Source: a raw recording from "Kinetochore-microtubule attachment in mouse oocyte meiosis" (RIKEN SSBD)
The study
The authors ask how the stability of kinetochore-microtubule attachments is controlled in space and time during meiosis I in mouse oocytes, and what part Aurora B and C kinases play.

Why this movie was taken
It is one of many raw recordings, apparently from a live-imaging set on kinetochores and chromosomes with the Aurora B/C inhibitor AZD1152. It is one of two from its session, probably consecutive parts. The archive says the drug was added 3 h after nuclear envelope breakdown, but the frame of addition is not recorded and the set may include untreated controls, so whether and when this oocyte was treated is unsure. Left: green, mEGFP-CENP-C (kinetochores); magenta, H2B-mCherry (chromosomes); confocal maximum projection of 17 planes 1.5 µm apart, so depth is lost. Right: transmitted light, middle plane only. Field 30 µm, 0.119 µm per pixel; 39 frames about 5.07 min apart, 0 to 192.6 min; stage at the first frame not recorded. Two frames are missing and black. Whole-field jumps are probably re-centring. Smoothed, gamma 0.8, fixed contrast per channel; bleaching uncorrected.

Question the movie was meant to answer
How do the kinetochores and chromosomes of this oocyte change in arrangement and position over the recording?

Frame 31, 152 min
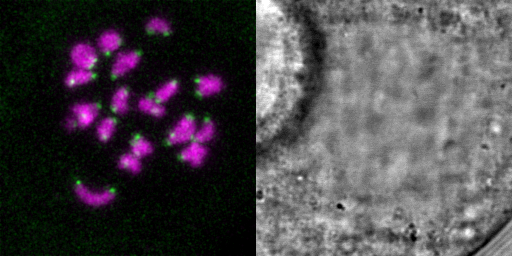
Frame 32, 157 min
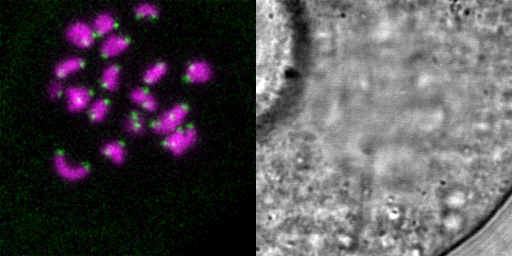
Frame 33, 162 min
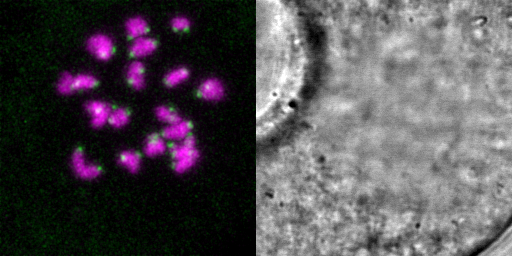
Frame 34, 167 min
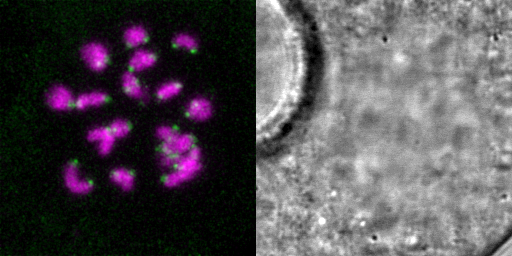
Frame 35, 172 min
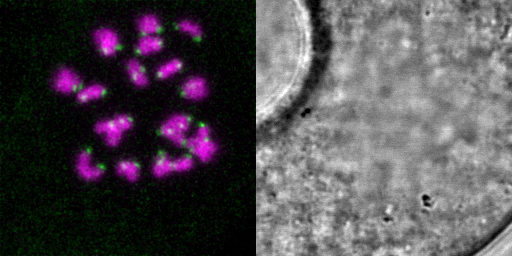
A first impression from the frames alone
Bivalent axes pivot together while the map of bivalent positions hardly turns. Seen: between 152 and 182 min most traced kinetochore axes rotate in the same sense by tens of degrees, whereas bivalent positions turn by only a few degrees. A rigid rotation would turn both equally. Inference: each bivalent may be reorienting to a common force direction that is itself swinging, as if the spindle axis were still being chosen. This would be a way to read the unlabelled spindle axis from chromosomes alone. A common tilt of the microtubule mass in depth could contribute.

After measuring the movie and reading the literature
Paired chromosomes swing together; their map hardly turns
In one mouse egg cell, all 12 paired chromosomes that could be traced swung the same way by about 40 degrees in half an hour in the flattened image while the pattern of their positions deformed but turned only about 6 degrees, and whether this is a turning spindle, a tilt in depth or separate re-aiming cannot be settled without the lost depth and a spindle label.

What could not be tested comes first. The claim that bivalents pivot independently needs a 3D correction and a spindle marker; this is a maximum projection without a microtubule label. Projection could have produced some or all of the mismatch between axes and positions. One oocyte was traced, by one reader, and the sister oocyte does not clearly repeat it.

The pivot in the image is real. Foci were detected by program and paired by eye. Between 152 and 182 min 12 of 12 bivalents traceable at both ends turned clockwise, median 41 degrees. Whole-image chromosome texture, needing no tracing, also turned clockwise overall, though weakly coherent and not monotonic. Axes became more parallel, order 0.61 to 0.90. Convergence alone is insufficient, because axes already near -45 to -55 degrees moved on together.

Positions of the same bivalents turned 6 degrees, interval -8 to 16. In the first half they did turn, by 13 degrees against 23 for the axes. In the second half they turned -5 while axes turned 21, in 12 of 13 bivalents. That second half is the strongest evidence for the first reader. The map is not fixed, however: it shrinks to 0.86 and individual azimuths change by -50 to +65 degrees, so a single angle describes it poorly.

I had read the array's flattening direction as turning with the axes. A check goes against this: the turn is confined to the first ten minutes, falls from about 29 to 11 degrees when edge chromosomes are kept, and has no useful confidence interval. It supports neither side.

Tilt in depth is also undecided. Rotation fitted to positions alone predicts 35 of the 41 degrees, but an arbitrarily turned tilt axis fits the axes equally. A common swing predicts held-out axes slightly better, 8 against 10-12 degrees.

In the sister oocyte five traced axes had mixed signs over 28-33, four of five were positive over 28-31, and weak texture swung the other way.

The best reading is an emerging spindle axis changing its projected direction while chromosomes bi-orient and congress; this is inferred. The interval is probably before drug addition, about 2.2-2.8 h after envelope breakdown. Reading a spindle axis from chromosome positions is already published in mouse oocytes (PMC12457643); what would be new is that kinetochore axes and positions disagree. The source paper's full text was unavailable.

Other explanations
The first two are forms of the best explanation, not separate shares of probability.
1. Axes reorient to a swinging direction while places stay (first reader), about 0.3. For: mismatch in 34-37; after removing the in-plane turn of positions (6 deg) all 12 residuals remain positive, at least 15 deg; a common swing predicts held-out axes a little better (error 8 deg against 10-12 for tilt). Against: 3D correction not possible; positions did turn 13 deg in 31-34.
2. Tilt of the array in depth plus congression, about 0.35. A 3D rotation fitted to positions alone (16 deg in plane, 42 deg tilt) with free axis depths predicts 35 of the 41 deg. But turning the tilt axis to any direction fits equally (rms 3.12-3.36 px), so this is neither support nor exclusion. Positions keep 3.7 px residual.
3. Fixed axis with convergence from a skewed start, about 0.15. For: order rises; slope of turn on starting angle -0.35, or -0.60 without O. Against: slope is not near -1.
4. Mis-pairing of foci or re-centring jumps, below 0.05: translation leaves angles unchanged.
5. AZD1152 effect, below 0.1: the nuclear ring is lost at about 15-20 min, so the interval is about 2.2-2.8 h after breakdown, before the stated 3 h addition (inferred).

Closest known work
Nearest opened: PMC12457643 (passages), mouse oocyte bipolarisation, which takes the spindle axis from principal components of 3D chromosome positions with an MTOC label. Same: axis read from chromosomes. Left as new: kinetochore axes turning by a different amount from the positions; not in the passages read.
PMC10329006 (passages): C. elegans homologue-pair angles to the spindle axis; orientation couples to bipolarisation. Holocentric, spindle-referenced.
PMC6063951 (passages): reversals of single driving bivalents 2-6 h after breakdown in mouse meiosis I; not a common swing.
PMC4501430 (passages): MTOC fragmentation and bipolar assembly. PMC7253481 (opened; terms met only its references). PMC7363986 (passages): summary of the source paper.
Kitajima et al. 2011, complete kinetochore tracking, cited by several of these, is the likeliest match and was not available.

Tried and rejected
My earlier reading, that the array's flattening direction turns with the axes, is withdrawn: the masked turn occurs only in 31-33, shrinks to 11 deg unmasked, and bootstraps are far too wide. Rigid 2D rotation of positions fits poorly (6.6 px). The 3D tilt test has no power. Focus midpoints and H2B centroids agree. An apparent lead of axes over plate in AZD_2_L6 was not used, as the offset keeps its sign when the turn reverses. Not done: second tracer, z-stack, spindle label.

